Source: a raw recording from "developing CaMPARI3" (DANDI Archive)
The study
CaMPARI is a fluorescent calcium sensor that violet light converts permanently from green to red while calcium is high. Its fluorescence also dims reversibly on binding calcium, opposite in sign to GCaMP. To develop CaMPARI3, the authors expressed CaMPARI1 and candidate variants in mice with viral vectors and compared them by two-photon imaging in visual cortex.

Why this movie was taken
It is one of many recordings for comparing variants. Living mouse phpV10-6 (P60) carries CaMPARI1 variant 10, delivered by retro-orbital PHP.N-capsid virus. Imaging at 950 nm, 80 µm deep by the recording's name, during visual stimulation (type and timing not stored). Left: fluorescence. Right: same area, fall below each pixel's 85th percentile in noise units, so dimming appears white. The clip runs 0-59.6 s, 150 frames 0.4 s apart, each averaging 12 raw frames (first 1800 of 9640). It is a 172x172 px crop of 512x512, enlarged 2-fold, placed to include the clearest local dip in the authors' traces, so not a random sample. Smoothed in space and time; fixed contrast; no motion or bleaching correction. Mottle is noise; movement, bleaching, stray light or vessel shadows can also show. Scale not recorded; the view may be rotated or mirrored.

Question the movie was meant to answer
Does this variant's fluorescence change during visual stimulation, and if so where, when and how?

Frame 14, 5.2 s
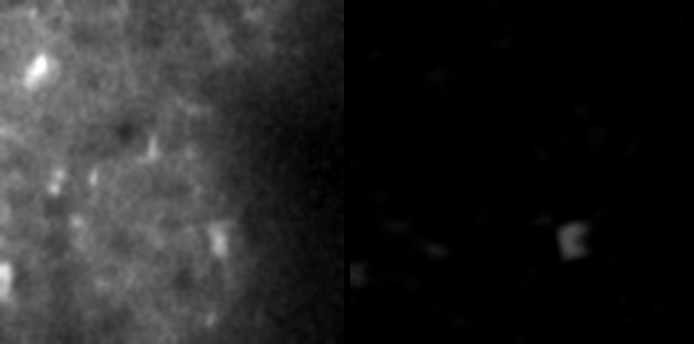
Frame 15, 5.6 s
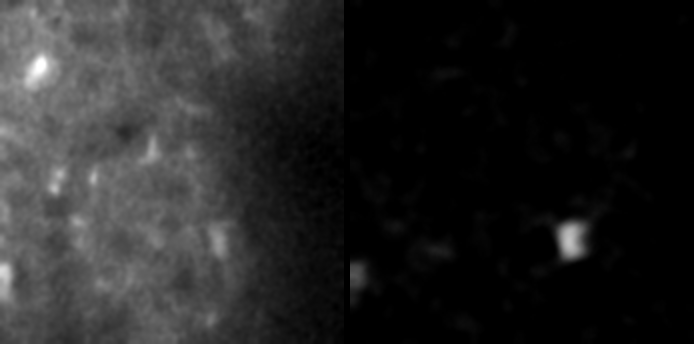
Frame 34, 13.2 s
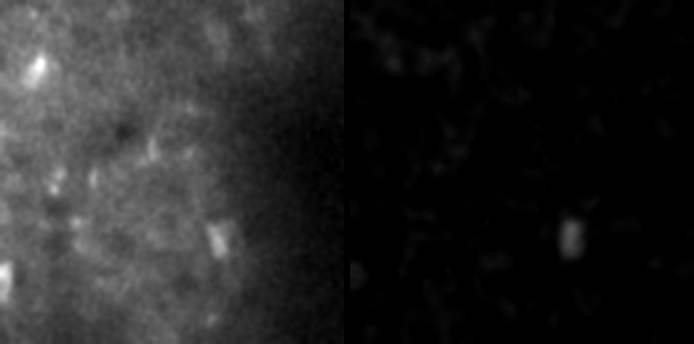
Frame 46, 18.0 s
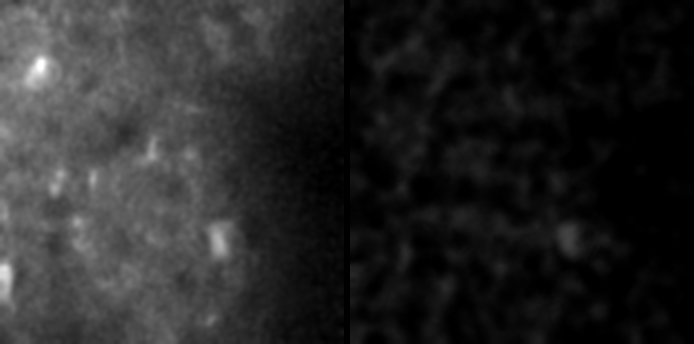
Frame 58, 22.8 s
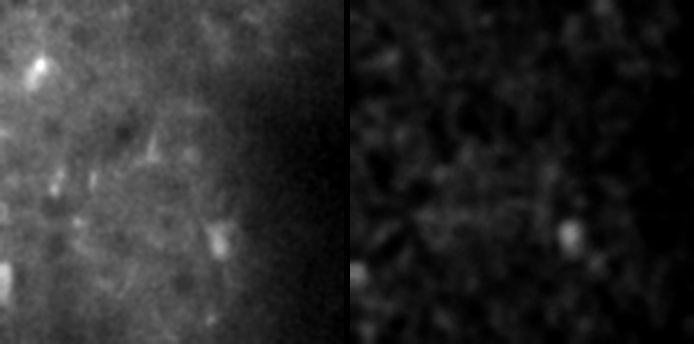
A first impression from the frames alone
Shared dips may follow a cycle of about 12 s, with the flank cell answering strongly in only two of five cycles. Seen in frames and notes: joint dimming starts near 4.6, 16.8, 29.4, 42.2 and 53.3 s, roughly 11-13 s apart. The 42.4 s and 53.6 s dips were noted as minor and left out of the summary's list of whole-tissue dips, which hid this spacing. Neuropil size falls over the series: about 4, 3, 3, 1 and 1%. The flank cell loses a quarter of its fluorescence in cycles one and three, about 5% in cycle two and very little in four and five. Known from the related work cited in the summary: 4 s gratings with 4 or 8 s of gray, and 4 + 8 s would give 12 s. Inference: the dips could be stimulus-locked, the unequal cell responses could be tuning to particular gratings, and the shrinking dips could be adaptation. The pattern was found after the fact. Other dips near 22, 47, 49.5 and 59.6 s do not fit a plain 12 s cycle, so chance is a serious rival.

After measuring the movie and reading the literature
Shared dips are real; 12-second rhythm unsupported
Three of the five proposed tissue-wide dimming events in this mouse visual cortex movie are real, but the 12-second rhythm drawn through them is not supported, and six recordings pooled point instead to a weak cycle of about 8 seconds whose cause is untested because no stimulus log exists.

The tests that would decide this, a stimulus log and the rest of the recording, are not available. What follows separates what is seen from what is inferred.

CaMPARI dims when calcium rises, so a dip shared by neuropil and cell bodies may be a population response. Of five proposed dips, three are clear. At 4.0, 16.4 and 28.8 s neuropil falls 5, 3 and 3% in all 56 tissue blocks, and the flank cell falls about 26, 10 and 24% even after registration. The other two, about 1%, are no larger than the 1.3% median fall at arbitrary times. Falls at 21.6, 46.0 and 48.4 s, left out, are larger. Shuffled intervals give a five-member chain of this spacing in 36% of cases. The apparent adaptation lies over an early loss of signal, 11% by 18 s.

A 12.2 s cycle reaches p=0.071 here and is below p=0.05 in none of five other movies. The same test finds injected regular 3% dips in 94% of trials, but only 39% if half the cycles are silent, so a gappy cycle is not excluded.

Pooled, the six movies peak at 8.35 s, with none of 1000 order-shuffles as high, with or without this movie. Singly, four of six pass p<0.05 at 8.3 s: this movie (0.015), other2, other4 and other6; other5, from this same mouse, and other3 do not. The plainest case is another mouse, with falls at 4.0, 12.4, 20.4, 28.4 and 36.0 s.

The nearest paper opened, PMC9871923, used eight directions, five repeats, 4 s gratings and 4 or 8 s of gray. Forty 8 s trials last 320 s, close to the 321 s of these recordings at a nominal 30 Hz; forty 12 s trials would last 480 s. That this protocol was used is inference.

Much speaks against a clean grating response: 13% of variance, three nearly empty cycles, a strong off-cycle dip at 16.4 s, p=0.207 at exactly 8.0 s, and movement correlated with the traces of other4 and other5. The dark vessel area also dims slightly, so an optical or axial contribution to neuropil is possible; it would not give 25% in one cell. Ongoing population activity, known in V1 neuropil, probably contributes. The flank cell is strong in two of seven cycles; tuning is compatible but untested.

Smoothing and averaging cannot create these rhythms, though the clips were chosen around clear dips. Verdict: real dips, an unsupported 12 s cycle, and probably ordinary causes.

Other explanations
A. True 12 s gratings (4+8 s gray): about 6%. For: protocol exists, p=0.071 here. Against: 0 of 5 other movies, recording length.
B. Spontaneous or brain-state population events alone: about 30%. For: irregular timing, off-cycle dips at 16.4 and 48.4 s, upper and lower neuropil correlated 0.90; coherent stimulus-independent neuropil activity is known. Against: a common period across movies.
C. Movement or focus: minor for this movie, not excluded axially. Against my reading: y-shift correlates 0.83 with detrended neuropil, and in other4 x-shift correlates -0.61 and in other5 0.49 with the trace, so some of the 8 s rhythm could be motion-linked. For it: drift about 0.6 px, registration leaves the trace unchanged (r=0.9998), local registration here r about 0.3 with no consistent jump at events.
D. Laser, absorption or stray light: the dark vessel area also dims 0.8-2.4% at the events and falls scale with brightness (r 0.49-0.76). A constant additive light change does not fit; a multiplicative one could add to neuropil dips but not to 25% in one cell.
E. Flank tuning: 2 of 7 cycles strong (25.6, 20.5%), five at 1-7%. Compatible, untested: no direction is known to repeat within the minute.
F. Adaptation: untested, confounded with drift.

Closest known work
PMC9871923 (opened, nearest): V1, 950 nm, 30 frames/s, CaMPARI1 and 2 somatic dimming to 4 s gratings with 4 or 8 s gray, tuned cells. Differs: local AAV, no variant 10, no neuropil timing in the passages read.
PMC5519560 (opened, passages): V1 neuropil follows gratings more reliably than somata and carries coherent stimulus-independent modulation, stronger under light anaesthesia; positive indicators (OGB, GCaMP6s), brief gratings.
PMC10570384 (opened, passages): 4+4 s gratings for jGCaMP7s, 8 s gray for photoconversion.
PMC6202339 (opened, passages): CaMPARI2 responses to eight grating directions in V1.
PMC10213453 (search abstract only, not opened): sensory responses after intravenous delivery of calcium sensors.
Left as new: at most this variant and delivery route; no new physiology.

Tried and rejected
Fits to detrended fluorescence were dominated by slow components at 14-17 s and showed no significant 8 s peak. A clock of exactly 8.0 s did not fit this movie. Autoregressive surrogates proved lenient and were replaced by order-shuffling for the main counts; the clock-coherence test in a check was not redone this way. Flank-minus-neuropil in a check is unusable (normaliser near zero); the annulus version is in a check. No duplicate frames. Clip-time fall phases lie at 4.0-5.4 s in five of six movies, while on the recording clock other6 is at 6.2 s and other5 at 3.6 s; three share the recording start and clips are placed around a dip, so this was not used as evidence. A check failed and was redone as a check.
Display and excerpting: smoothing of 0.4 s and 12-frame averaging cannot make an 8 or 12 s rhythm. The right panel's percentile baseline exaggerates late mottle, so only the left panel was measured. Choosing the clip and crop around the clearest dip inflates dip size and the flank response; one dip per clip cannot by itself make a period, but six non-random clips are not a sample.

